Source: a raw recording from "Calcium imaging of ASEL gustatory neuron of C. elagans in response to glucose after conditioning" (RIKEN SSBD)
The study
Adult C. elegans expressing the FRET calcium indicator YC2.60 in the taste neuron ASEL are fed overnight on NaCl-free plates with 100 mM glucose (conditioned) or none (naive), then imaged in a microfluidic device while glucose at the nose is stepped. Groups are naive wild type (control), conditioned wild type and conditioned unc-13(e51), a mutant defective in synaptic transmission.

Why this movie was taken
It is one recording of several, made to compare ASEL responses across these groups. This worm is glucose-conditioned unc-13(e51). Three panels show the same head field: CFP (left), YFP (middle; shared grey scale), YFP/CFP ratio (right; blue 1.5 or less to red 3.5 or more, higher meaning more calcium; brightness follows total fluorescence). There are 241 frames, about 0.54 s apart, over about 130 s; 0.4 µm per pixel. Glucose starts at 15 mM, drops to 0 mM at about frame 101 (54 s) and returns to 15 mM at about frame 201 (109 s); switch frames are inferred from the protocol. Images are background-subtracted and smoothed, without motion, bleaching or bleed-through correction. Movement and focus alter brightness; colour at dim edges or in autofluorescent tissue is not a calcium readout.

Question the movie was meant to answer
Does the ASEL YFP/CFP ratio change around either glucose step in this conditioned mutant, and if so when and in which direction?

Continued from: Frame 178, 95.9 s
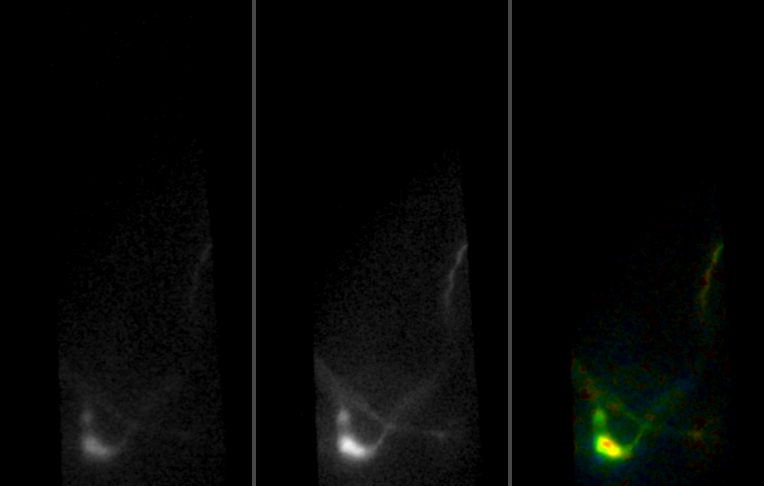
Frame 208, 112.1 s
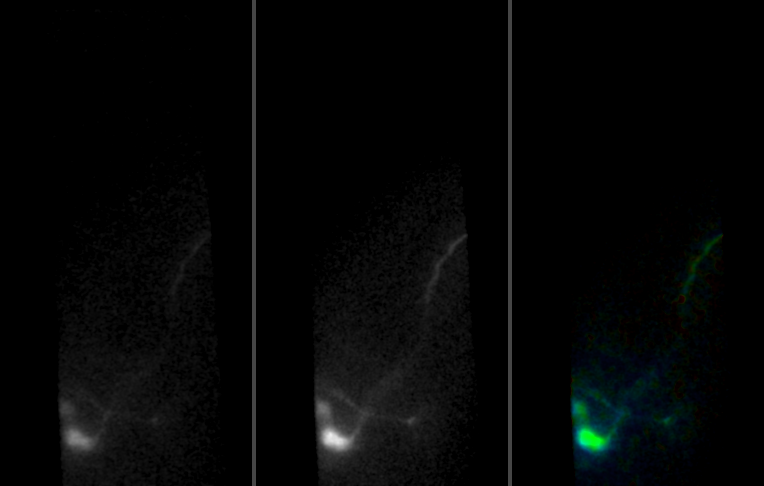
ASEL's calcium falls steeply at the inferred return of glucose, the reverse of its rise on removal. Before this, the earlier decline has stopped: the soma's YFP/CFP ratio holds at about 2.9 to 3.1 from 95.9 to 108.9 s. My 95.9 s adaptation idea is therefore weaker, since that drop settled into a slightly lower plateau. The ratio starts down at 109.4 s and reaches about 2.4 by 112.1 s.

CFP brightens by about 15% while YFP dims by about 5%, as expected when YC2.60 releases calcium. The smaller patch and the process leaving the soma fall too; the probable dendrite falls less so far. The haze beside the soma follows, as scattered ASEL light should, while head tissue nearer the nose shows no lasting shift. The opposite changes in the two channels make a calcium fall the best explanation.

Glucose probably removes the sensory drive that kept calcium channels open, letting pumps and exchangers dominate. Opposite changes at both steps in *unc-13* strengthen the case for sensing within ASEL, though gap junctions, peptides and flow remain possible.

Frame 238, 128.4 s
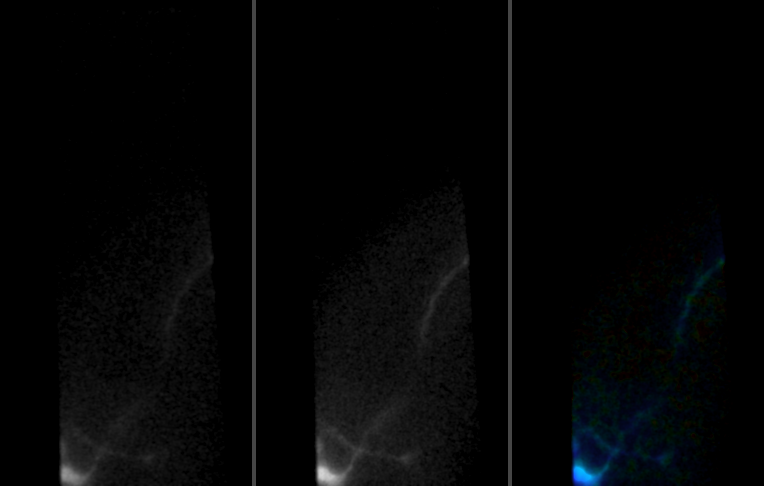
ASEL's calcium keeps falling after the inferred return of glucose until it reaches the lowest level seen early in the recording, so the drop at 112.1 s was the start of a sustained decline. The soma's YFP/CFP ratio drops to about 2.1 by 114.8 s, then more slowly to roughly 1.75 by 123 s, and edges up only slightly to 1.8 at 128.4 s. The smaller patch falls with it, though the field edge makes its later values unreliable. The process leaving the soma and the probable dendrite fall too.

Calcium channels probably close while pumps and exchangers clear calcium. The fall has a time constant near 5 s, slower than the rise of about 2 s, and YC2.60's slow release may stretch it.

The final level lies below the 2.1 or so just before glucose removal, but matches the trough at about 4 to 10 s, when ASEL was also in 15 mM glucose. ASEL has therefore returned to its own quiet floor rather than undershot it. Both channels are about as bright as in that early trough, so YFP bleaching is not evident.

This conditioned *unc-13* animal therefore shows a rise at glucose removal and a fall at its return. That favours sensing within ASEL, although gap junctions, peptides or flow effects cannot be excluded.

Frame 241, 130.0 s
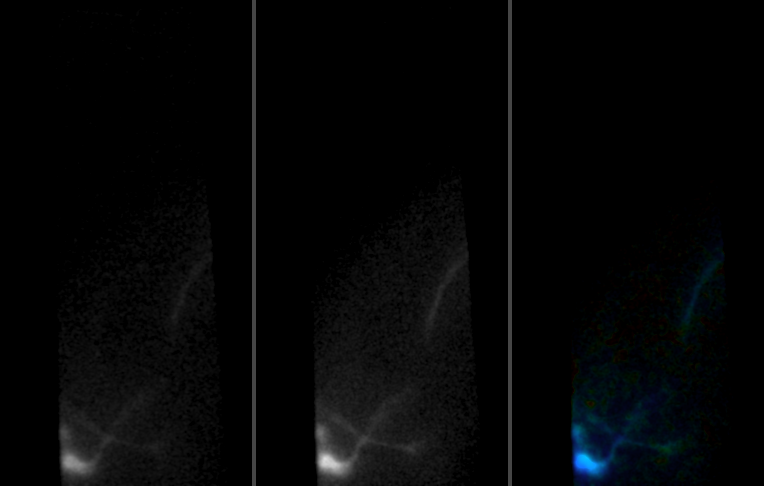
ASEL's calcium stays low about 21 s after the inferred return of glucose, with no clear change over this last interval. The soma's YFP/CFP ratio remains near 1.8, so channel closure and calcium removal have probably reached a new balance, with no sign of a rebound.

The head shifts and brings more of the soma into view, yet its ratio stays low, so clipping at the field edge does not produce the low reading. The level matches ASEL's quiet floor in the first 10 s, before its swings began, so it need not mean that glucose suppresses the cell beyond its resting state. The probable dendrite and the side strand flicker in ratio but are too dim to interpret.

The recording ends too soon to show whether spontaneous swings resume. Their return in glucose would show that the swings seen before removal are part of ASEL's ordinary activity in glucose.

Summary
ASEL carries taste information from its sensory ending at the nose to synapses in the nerve ring. Calcium entering as the cell depolarizes raises the YC2.60 YFP/CFP ratio; pumps and exchangers bring it down. In 15 mM glucose, the soma began near 1.75, rose at 11 to 13.5 s to about 2.1 and then stayed mostly between 1.9 and 2.1. It swung to about 2.3 at 45 s and 2.45 at 51.5 s. At the inferred glucose removal its ratio turned up from 2.15 at 54.2 s to 2.7 by 55.2 s, nearly 3.2 by 57.4 s and 3.3 by 60.7 s. It stayed at 3.3 to 3.5 until about 88 s, then stepped to a plateau near 3.0. At the inferred return it began falling at 109.4 s, reached 2.4 by 112.1 s and about 1.75 by 123 s, and stayed low to 130 s. Glucose removal probably depolarizes ASEL and its return ends that drive. With UNC-13-dependent release severely impaired, this favours sensing within ASEL, though gap junctions and peptides remain possible. In other work the partner neuron ASER also keeps its NaCl-decrease response in *unc-13(e51)* (PMC8429449).

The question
Yes: the ratio rises at glucose removal, starting between 54.2 and 54.7 s, and falls at its return, starting between 108.9 and 109.4 s and continuing to about 123 s. The frames at 45.0, 61.8, 80.2 and 130.0 s show the contrast. The rise exceeds and outlasts every earlier swing. CFP drops about 20% while YFP rises at removal, and the channels reverse at return, so motion or focus is an unlikely main cause. Five companion recordings (two *unc-13*, one conditioned wild type, two naive wild type) rise within the same half second of the protocol, so coincidence is unlikely. The two naive worms respond too, so overnight glucose is not required for the rise itself. Effects of conditioning or *unc-13* on its size or duration need the full groups. The switch times remain inferred, and flow or osmotic effects of the switch are not excluded.

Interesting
1. ASEL's calcium rises when glucose leaves, whereas in other work it rises when NaCl increases (PMC6401061). Glucose may act through a different or inhibitory pathway, or the cell may sense osmolarity or flow. The polarity here is fairly certain, the mechanism is not. Test osmotically matched sorbitol, buffer-to-buffer switches and *tax-4* mutants, and give NaCl steps to the same animals.

2. ASEL fluctuates before any step, despite impaired UNC-13-dependent release. Its own channels could drive this, as could peptides or gap junctions. The rises at 11 to 13.5 s, 42 to 45 s and 49 to 51.5 s are probably real, because CFP falls as YFP rises; the smaller ones are near flicker. Record longer in constant glucose with a calcium-insensitive reference, in *unc-31* and gap-junction mutants.

3. Calcium stays high for the whole glucose-free period of about 55 s, with only one small step down, then returns over about 14 s to the floor seen at the start. This suggests a tonic signal with weak adaptation. The end level matches the early trough with both channels as bright, so neither an undershoot nor bleaching is evident. The fall's time constant near 5 s, against about 2 s for the rise, may partly reflect YC2.60's slow release. Vary the glucose-free period, record voltage and repeat with a faster indicator.

